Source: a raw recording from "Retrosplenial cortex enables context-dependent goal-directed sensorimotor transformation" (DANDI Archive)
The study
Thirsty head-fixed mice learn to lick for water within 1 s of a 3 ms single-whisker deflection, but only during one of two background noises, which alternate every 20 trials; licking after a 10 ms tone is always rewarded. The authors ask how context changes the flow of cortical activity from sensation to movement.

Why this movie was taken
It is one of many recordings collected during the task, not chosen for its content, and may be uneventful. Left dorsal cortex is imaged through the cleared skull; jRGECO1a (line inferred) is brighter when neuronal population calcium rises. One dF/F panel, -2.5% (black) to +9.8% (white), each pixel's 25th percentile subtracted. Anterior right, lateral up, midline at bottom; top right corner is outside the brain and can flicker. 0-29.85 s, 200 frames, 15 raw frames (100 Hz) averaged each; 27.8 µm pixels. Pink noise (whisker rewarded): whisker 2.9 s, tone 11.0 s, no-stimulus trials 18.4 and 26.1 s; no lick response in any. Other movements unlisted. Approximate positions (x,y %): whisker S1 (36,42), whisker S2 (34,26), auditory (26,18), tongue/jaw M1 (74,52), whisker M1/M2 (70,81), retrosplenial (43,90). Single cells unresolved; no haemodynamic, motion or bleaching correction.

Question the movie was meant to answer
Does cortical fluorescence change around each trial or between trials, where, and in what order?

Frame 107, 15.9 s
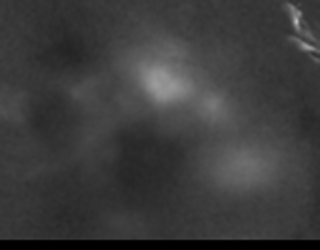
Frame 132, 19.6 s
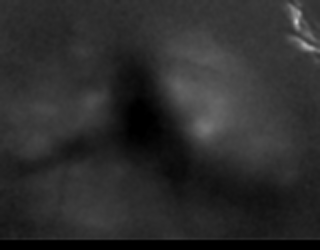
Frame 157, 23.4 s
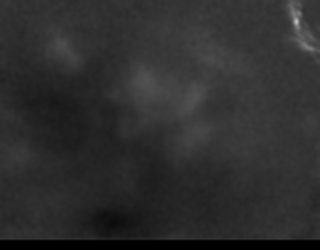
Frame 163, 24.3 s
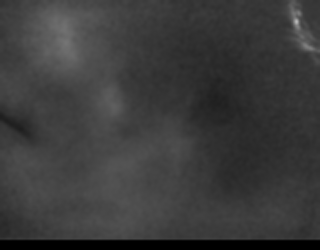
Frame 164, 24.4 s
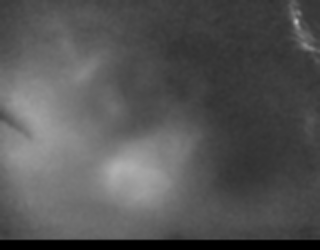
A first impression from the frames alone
Whisker-side and mouth-side cortex swap activity and silence across a narrow border. The frames show neighbouring populations in opposite states that then reverse. At 17.0 and 18.8 s a focus at anterior whisker S1 is active while cortex just anterior is low. At 19.5-19.6 s whisker-side cortex is deeply silent, with active foci immediately on the mouth side. By 20.4 s the mouth side is below the display range and the cortex along whisker S1 has recovered. The 14.4 s frame shows the same arrangement: a compact silent hole at anterior S1 beside active tongue/jaw foci. The notes treat the silences one at a time as fatigue, inhibition or lost drive. Repeated reversal suggests push-pull competition between body-part maps, through lateral inhibition or a thalamic gate. The two sides also surge together at 16.2 s, so the opposition would depend on state. The mechanism is inference.

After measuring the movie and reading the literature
Whisker and mouth cortex do not take turns
In a mouse that did not lick, neighbouring whisker and mouth areas of cortex had opposite brightness in 14 of 200 frames, with only one quick swap, but over the 30 seconds they were positively correlated, so the clip gives no sign that one area switches the other off.

The claim is that whisker and mouth maps in mouse somatosensory cortex silence each other in turn. First, what could not be tested: there was no whisker or jaw video, 100 Hz data, haemodynamic correction or silencing, so cause is open.

Part of the picture is real. At 18.75-18.9 s anterior whisker S1 is bright and the tongue/jaw side low; at 19.5-19.65 s this is reversed; at 16.2 s both surge. Opposite states fill 14 of 200 frames, with one swap inside 1.5 s. But the 17.0 s contrast is weak, whisker cortex has not recovered at 20.4 s, and the 19.5 s hole is a different patch from the 18.8 s focus.

Push-pull predicts that one side falls as the other rises. For this pair it does not: correlation is positive in 4 of 4 jRGECO1a clips (3 mice), raw, after removing the global or the retrosplenial signal, and in the quieter half. In this clip both sides are raised in 98 of 200 frames, and peaks on either side go with a mean rise on the other.

Several measurements go the other way. This clip's opposite frames exceed 99% of equally spaced pairs, though other jRGECO1a clips reach only 67-82%. Raw coupling is at the 6th percentile here, and in quieter frames r is only 0.13. Two other pairs, hole-mouth2 and wS1-tjS1, turn negative after global removal and beat time-shift nulls. The first does not repeat in this mouse's other clip; the second is also slightly negative in 2 of 2 tdTomato clips. That regression is known to push correlations negative, and its sign depends on ROI placement. So separate, loosely coupled maps explain the data; weak competition under shared drive is not excluded.

The local differences are probably calcium: 4-8 times smaller, with no opposite frames, in 2 of 2 tdTomato clips. Averaging 15 frames cannot produce opposition lasting several frames but would hide faster exchange. The percentile baseline makes 'silence' relative, yet 12 opposite frames survive a different zero. Thirty seconds of a long session may not be typical.

My reading is that two maps share a drive, perhaps movement or arousal (inferred), plus brief local activity and pauses. One episode may contain a moving wave; the mouth-side lead in this mouse does not stand out from control pairs.

The nearest paper opened, PMC8285666, shows stimulus-locked orofacial suppression after whisker deflection. The source paper plots pre-stimulus correlations among these areas; I found no alternation in the passages read. What is left as new is a few unlocked opposite frames, of low interest.

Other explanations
1. Mutual push-pull by lateral inhibition or a thalamic gate (about 8%). For: 14 opposite frames and 1 quick swap; hole-mouth2 r -0.30 after global removal (7th percentile), -0.54 in 12-21.6 s, with more opposite frames than any time shift (p 0.00) and a zero-lag minimum of -0.34 (p 0.00); wS1-tjS1 global-removed r -0.19 here and -0.33 in PB175's other movie (3rd percentile), zero-lag minima -0.31 and -0.29 (both p 0.00), and -0.24 in PB177 with more opposite frames than any shift (p 0.00). Against: raw r of those pairs is positive in every clip; hole-mouth2 is +0.02 in PB175's other movie; wS1-tjS1 is +0.01 in PB176 and -0.15, -0.08 in tdTomato; its 18th percentile here is ordinary. Time-shift p values ignore the negatives that regression creates.

2. Moving wave with a trailing pause (about 12% as main account). For: bright patch moves 64,41 -> 56,37 -> 53,46 -> 41,47 -> 37,61 over frames 132-136 (one episode). Mouth side leads aWS1 by 0.3-0.6 s in both PB175 clips (peak 0.22, p 0.12; 0.26, p 0.00). Against: that lead asymmetry is not special against equal-distance pairs (73rd and 92nd percentile) and is absent in two other mice; 0.15 s frames are coarse.

3. Haemodynamics, motion or flicker (about 3%). For: no correction. Against: 0 opposite frames in 2 of 2 tdTomato clips, though these are other mice and states.

4. Processing (about 2% as sole cause). 15-frame averaging cannot create opposition lasting several frames but would hide alternation faster than about 0.3 s. Percentile subtraction sets the zero and makes 'silence' relative; clipping hides depth; 12 opposite frames survive a change of zero. A 30 s excerpt (3000 of 603444 raw frames) may be unrepresentative.

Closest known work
Nearest: PMC8285666 (Esmaeili et al. 2021; opened): same group and imaging type; after whisker deflection wS1/wS2 activate and orofacial cortex (tjS1/tjM1) is transiently suppressed in hit trials of trained mice. Same: whisker up, mouth down. Differs: stimulus-locked, averaged, one direction, delay task. Left as new here: only unlocked opposite frames in both directions, without evidence of exchange.
PMC13313688 (source; opened): correlations among the same areas.
PMC5328594 (opened): spontaneous mesoscale motifs in awake and anaesthetised mice; no whisker-mouth opposition in the passages seen.
PMC9722264 (opened): slow-wave-like activity can be local and can occur in awake rest; a lead for local pauses.
PMC5489207 (opened): global regression tends to create negative correlations.
PMC6859494 (abstract only): different roles of wS1 and tjM1 in licking.

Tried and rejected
Zero-lag and lagged correlation, raw, high-passed and global-removed, with equal-distance and time-shift controls: no specific anticorrelation for aWS1-tjS1. ROI pairs on the visible holes and foci: hole-mouth2 and wS1-tjS1 negative only after regression. Further lagged negatives: hole14.4-focus pair -0.28 at 0.6 s here (p 0.00) and -0.24 at 0.75 s in PB176 (p 0.00), focus-dark pair -0.20 at 0.75 s in PB176 (p 0.01); these pairs are positive at zero lag, and such dips are also seen in single-site autocorrelations. Many pairs and lags were tried without multiple-test correction. Peak-triggered averages: co-activation. Seed maps serve as a positive check by recovering area-shaped blobs; the tjS1 negative zone is posteromedial rather than aWS1. Half-clip lag curves are unstable. Added for this check: quieter unclipped frames, retrosplenial removal, frame differences, ROI shifts, lead asymmetry, swap counts. ROI shifts turn global-removed r negative in 9, 43, 11 and 17% of placements in jRGECO1a clips and 35, 38% in tdTomato, so that sign depends on placement. My earlier mouth-lead hint did not beat equal-distance pairs. Not available: 100 Hz data, video. Searches in checks found no report of spontaneous whisker-mouth alternation; a negative search only.

